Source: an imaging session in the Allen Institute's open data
# A tenth of a second too late: inhibitory neurons in the visual cortex of a mouse still learning its task

This mouse was slow. She had about 0.7 s to lick after a picture changed, and she often just missed the deadline. On 70 changes she braked, licked and got water. On 32 others she braked just as hard, licked a little later and got nothing. The inhibitory neurons of her primary visual cortex answered both kinds of change with the same burst. A second later they had gone opposite ways, falling below their starting level as she stood drinking and staying above it as she ran on from a dry lick.

For the first third of a second, then, these cells report the screen: which picture is there, and whether it differs from the last. They do so nearly as well when the mouse ignores it. Afterwards they also reflect what she does and what comes of it.

## The circuit and the experiment

Cortical inhibitory neurons fall into a few families, known from other work. Parvalbumin (PV) cells restrain the cell bodies of excitatory neurons, and somatostatin (SST) cells restrain their dendrites. VIP cells mainly inhibit other inhibitory cells. Neurogliaform cells, common in layer 1, spread slow inhibition near the surface. Here all the families carried the calcium indicator jGCaMP8s and could not be told apart, so every family name attached to a result below is a guess.

A two-photon microscope followed 466 cells for an hour, 9.5 times a second, in eight planes of one 400 µm-wide column. The planes lay 34 to 322 µm deep, from layer 1 to roughly the bottom of layer 2/3, and drifted by up to 17 µm, most near the surface. Activity is given as a percentage of each cell's usual brightness, after removing all the glow of the surrounding axons and dendrites, the neuropil. A milder correction roughly doubles the average effects of flashes and water. The glow itself began to rise within about 50 ms of each flash.

The mouse, a head-fixed adult female, was at the training stage that introduces natural photographs. One of eight images flashed for 0.25 s every 0.75 s, with grey in between. It repeated for a while and then changed, 284 times in all, 17 of them with a free drop of water. For 39 minutes she worked, licking in time to 48% of 146 ordinary changes, against 11% of comparable repeats. Then she gave up and caught only one of the last 121. She ran on her disc for 92% of the hour, averaging 15 cm/s while working and 28 cm/s afterwards.

## 1. Most inhibitory cells are quieter after water than after a dry lick

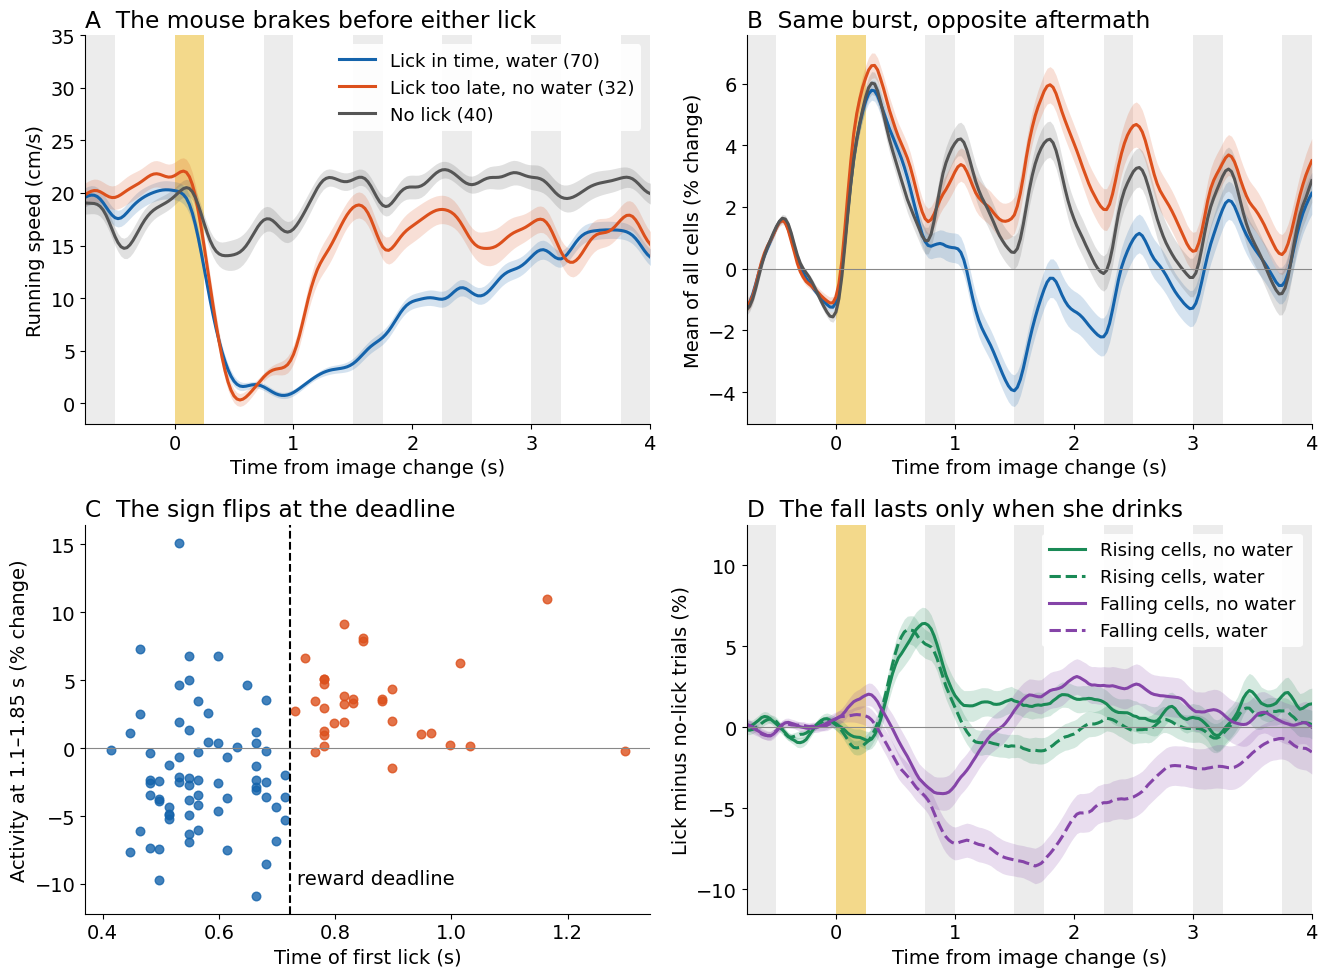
In the figures, gold marks the changed image, grey bars mark repeats, and bands and error bars are standard errors.

Timely and late licks began alike. About 0.2 s after the change the mouse started to brake, dropping from about 20 cm/s to 2 cm/s (panel A). Between 1.1 and 1.85 s, however, the population sat 2.2% below its pre-change level if she had been given water, and 3.2% above it if she had not (panel B). Changes that drew no lick left it 2.3% above. Water trials were therefore the exception. With the images accounted for, 244 cells were reliably lower after water than after a late lick, and only four were higher. The difference appeared at every depth, and in the neuropil too.

The sign flipped at the deadline (panel C). The 22 slowest rewarded licks were followed by a fall of 2.9%, and the 20 fastest unrewarded licks by a rise of 3.6%. Typical licks in these two groups were only 0.12 s apart, so slowness itself is an unlikely cause.

This need not be a signal of reward value. With water the mouse stayed put and licked about 11 times. Without it she usually licked once and ran on. Allowing for running speed removed a fifth to a third of the 5.1% difference, but the two kinds of trial barely overlapped in speed, so standing still, drinking and reward cannot be cleanly separated. Twelve half-size free drops that she drank were followed by a dip of 0.5%, give or take 1.6%, too variable to help.

Reward is known to activate most VIP cells across the cortex during early learning of an auditory task (Szadai et al., 2022, eLife). The mixed population here moved mostly the other way. One possibility is that a few reward-driven cells silence the rest. A simpler guess is that drinking briefly withdraws the drive that accompanies active running, from excitatory and inhibitory cells together.

## 2. A brief stop divides the cells, and a long rest lowers most of them

Before the outcome mattered, the act of stopping to lick had already split the population. On 154 mistaken licks to an unchanged image, 94 cells (20%) rose and 122 (26%) fell, each group by about 3.5%. The same cells split the same way on the separate trials with real changes (panel D above). The rising cells gave a pulse lasting about half a second. The falling cells recovered within about a second of a dry lick, and stayed low for seconds only when she drank. Rising cells made up 11% of the top two planes and 29% of the bottom three.

Because the two groups nearly cancel, the population average hides this event. Part of the split is probably the brain shifting, carrying some cells into focus and others out. Among cells that dimmed as the focus slowly drifted, about half fell and only 5% rose. Among cells that brightened, 40% rose and 10% fell. Steady cells still divided evenly, so cell types with opposite responses to movement may also contribute.

Real rest acted more uniformly. During three halts early in the session, 83% of cells were lower than during running, and the population dropped by 11%, over four times the response to a repeated flash. A few short halts late in the session produced no drop. Once the mouse was moving, the mean level varied by little more than 1% between 3 cm/s and over 30 cm/s. Single cells did follow speed, in opposite directions: 29% gained more than 2% for every 10 cm/s, and 14% lost as much. Running is known to raise activity in PV, SST and VIP cells during visual stimulation (Pakan et al., 2016, eLife). Here the shared drop may reflect arousal, although pupil size was not available to check this.

## 3. A change stands out most near the surface

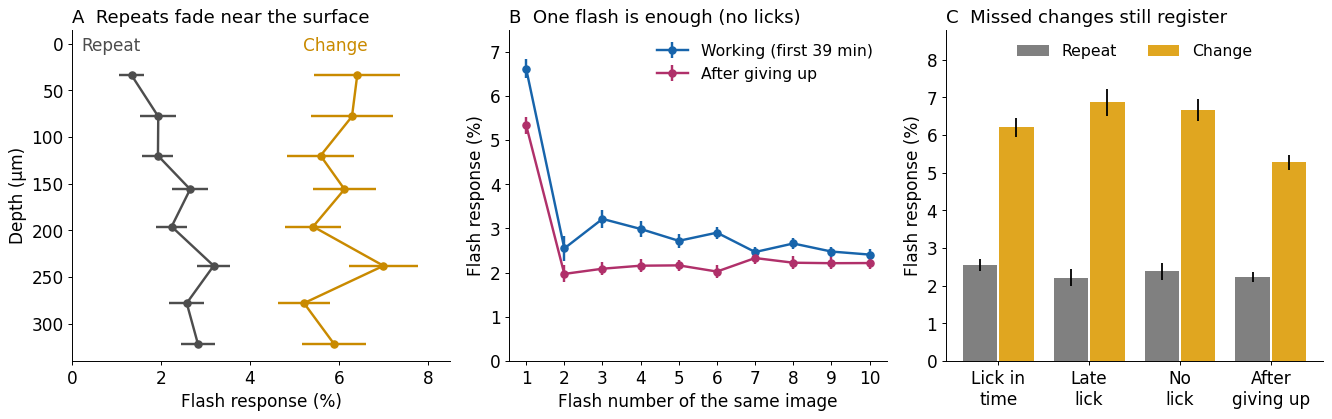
A repeated image raised the average cell by 2.3%, and a changed image raised it by 6.0%. Sixty percent of cells responded reliably more to changes, and 3% responded less. Even a cell's least favoured image drew a larger response when it had just appeared, 2.4% against 1.0%. The extra response was spent in a single flash, and the second presentation was already about as weak as the tenth (panel B).

The response to a change was about the same at every depth, but the response to repeats shrank towards the surface (panel A). A change was 3.9 times as effective as a repeat in the top two planes (95% interval 3.1 to 5.4), 2.5 times in the middle three, and 2.1 times in the bottom three (1.8 to 2.4). The milder neuropil correction narrows this to 2.9 against 2.0, and slower calcium decay near the surface could also inflate it. The plain difference between change and repeat pointed the same way, 4.7% against 3.1%, but was statistically borderline.

The likely mechanism is adaptation. Inputs used by one image weaken, and a different image arrives through fresher ones. A model built on weakening synapses matches neural responses and mouse errors in this task better than one built on persistent firing (Hu et al., 2021, PLoS Computational Biology). If the depth gradient reflects firing, visually driven inhibition near layer 1, where feedback from other areas arrives, is especially weighted towards moments when the scene changes.

## 4. The cells register the changes that the mouse misses

The burst was 6.2% before a timely lick, 6.9% before a late lick and 6.7% when no lick came (panel C above). No single cell's early response reliably distinguished hits from misses. A readout of the whole population, tested on trials it had not seen, detected 90% of the changes she caught and 93% of those she missed while working. It mistook 4% of repeats for changes.

Her success depended strongly on the picture. She caught 14 of 17 changes to one image and 2 of 18 to another, yet the cells signalled about 80% of the changes to each. Beyond such image effects, their first 0.3 s said nothing about whether she would lick in time. It predicted whether she would lick at all, but no better than the image's identity did. Each scored about 0.8, on a scale where 0.5 is chance and 1 is perfect, and combining them added nothing.

After she gave up, the burst shrank by 19% and the response to repeats by about 11%. The loss remained at matched running speeds and in cells of steady brightness, but lost motivation cannot be separated from the passage of time. The population still flagged 78% of the ignored changes. The mouse evidently noticed some too, since she slowed by about 5 cm/s after changes she did not lick to, against a brief dip of 2 cm/s after repeats. Many of her failures probably arose downstream of this circuit, in turning a detected change into a timely act.

## 5. Forty inhibitory cells identify the picture

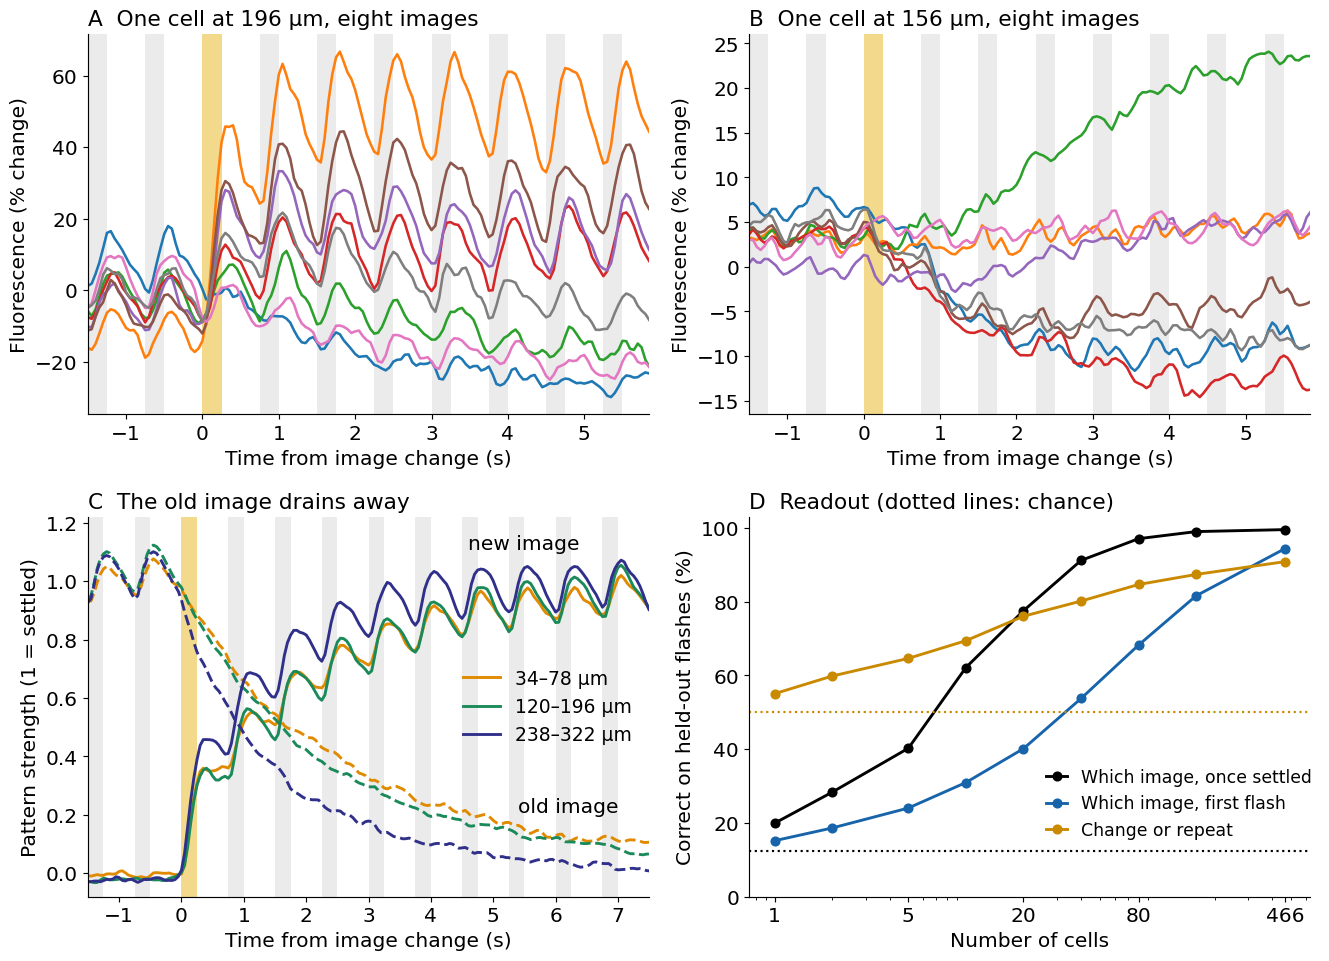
Inhibitory cells are often broadly tuned, but that still leaves room for preferences: 98% of these distinguished among the eight images, even at the end of the grey gap. Each image set a cell to its own level, on which the individual flashes rode as ripples. In the median cell, the best and worst images lay 19% apart, about eight times the average ripple. Some cells climbed in steps with each flash (panel A, one colour per image). Others barely followed the flashes and glided to a new level over seconds (panel B). Both examples are among the most strongly tuned cells.

Once an image had been repeated a few times, 10 randomly chosen cells identified it on 62% of flashes, where chance is 12.5%. Forty cells reached 91% and the whole population 99.5% (panel D). The first flash of an image gave 54% from 40 cells and 94% from all. Repeats did better because their signal had built up: the rise from one repeat alone gave only about 30% from 40 cells. Telling a change from a repeat reached 80% with 40 cells and 91% with all, where chance is 50%.

Running speed alone identified the image only 24% of the time, and allowing for it left 97% of cells tuned. Twenty patches of neuropil scored 58%, against 78% for twenty cells. The code was also stable. A readout learned in the first 20 minutes was 99% correct in the last 20, after the mouse had quit.

Preferences were unevenly shared. Two images were the favourites of 49% of cells, and two others were the worst for 51%. Most inhibitory cells in this area are known to carry information about natural images (Bugeon et al., 2022, Nature). Probably each one pools excitatory neighbours that view the same patch of the scene, giving a common bias, and samples them unevenly, giving it a preference of its own.

## 6. The previous picture lingers, probably as calcium

After a change, the old image's pattern faded slowly (panel C above). It took 1.9 s to halve in the top planes, 1.7 s in the middle and 1.0 s in the deepest. About a quarter remained after 3 s. The new pattern reached 38% of its final strength after one flash and 91% after six.

It is tempting to call this the memory that the task requires, but the evidence favours a duller reading. The old pattern decayed smoothly, and later flashes did not revive it. It lost 10% in 0.3 s of an ordinary grey gap and 12% in the same part of the gap after a change, so the new picture did little to erase it. Most likely, brief responses pile up as calcium in the cell bodies, which would also explain the large settled levels above, although fluorescence alone cannot rule out slowly fading firing. The faster decay at depth may reflect a different mix of cell types.

History did shape the next response, modestly. The burst ranged from 4.9% to 7.2% depending on which image came before, and it tended to be larger after images that had left the population low. Passive fading would produce that trend, but explains less than half of the spread. Longer runs of the old image gave slightly larger bursts (correlation 0.13). Neither a reward on the previous change nor the dissimilarity of the two images' activity patterns made a detectable difference.

## 7. Up to a quarter of the cells prefer the grey screen

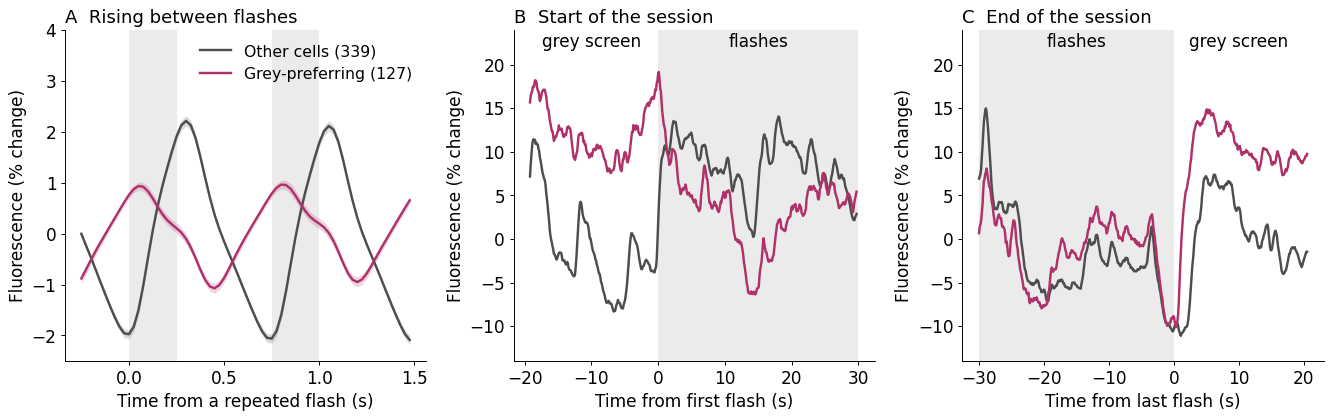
Repeated flashes excited 71% of cells and suppressed 13%. An overlapping 22% climbed during the grey gap. Together, the suppressed and climbing cells numbered 127, or 27%. On average they peaked just as the next image arrived and then fell for 0.4 s, out of step with the rest (panel A). They made up 38% of the top two planes and only 12% at 238 µm, but were common again at 278 µm. The climb is sturdier than the suppression. The milder neuropil correction leaves 80 climbers instead of 102, about one cell in six, but only 6 suppressed cells instead of 61.

A rise before each flash looks like anticipation. The blank periods at either end of the session suggest something simpler. Before the first image appeared, these cells were 9% more active than during the opening flashes, while the other cells were 9% less active (panel B). When the flashes ended they rose by 11% and stayed high for the remaining 20 s, while the others rose only briefly (panel C). Both shifts held under the milder correction, but each happened only once, and only about half the group showed both. The climb between flashes continued after the mouse stopped working, and on flashes when her speed held steady. Many of these cells seem to be active on a blank screen, held down by the pictures, and recovering in between.

They joined the change burst weakly, rising 1.0% against 7.8% for the other cells, or 5% against 12% under the milder correction. They also ended lowest after water, 4.8% down against 1.2%, but they were lower after dry licks too. The gap between water and a dry lick was 4 to 5% in both groups.

In well-trained mice, VIP cells are suppressed by familiar images and ramp up between them (Garrett et al., 2020, eLife). Cells of the rarer Sncg family are also suppressed by visual stimuli (Bugeon et al., 2022). Either could be present here, perhaps held down by image-driven SST cells. If these are VIP cells, their ramp is already in place during training, and their fall after water is at odds with the reward response reported in other tasks.

## What this adds up to

In this one mouse, the inhibitory network held a precise description of the picture and a strong signal of change while her performance was still poor. A majority of cells followed the images, a minority climbed between them, and both were lower while she stood drinking than after a dry lick. One guess is that this lull in inhibition, arriving about a second after a rewarded picture, gives the cortex an opening to learn. Testing it would take recordings of the excitatory cells as well, to see whether they are released at that moment or simply fall quiet too.

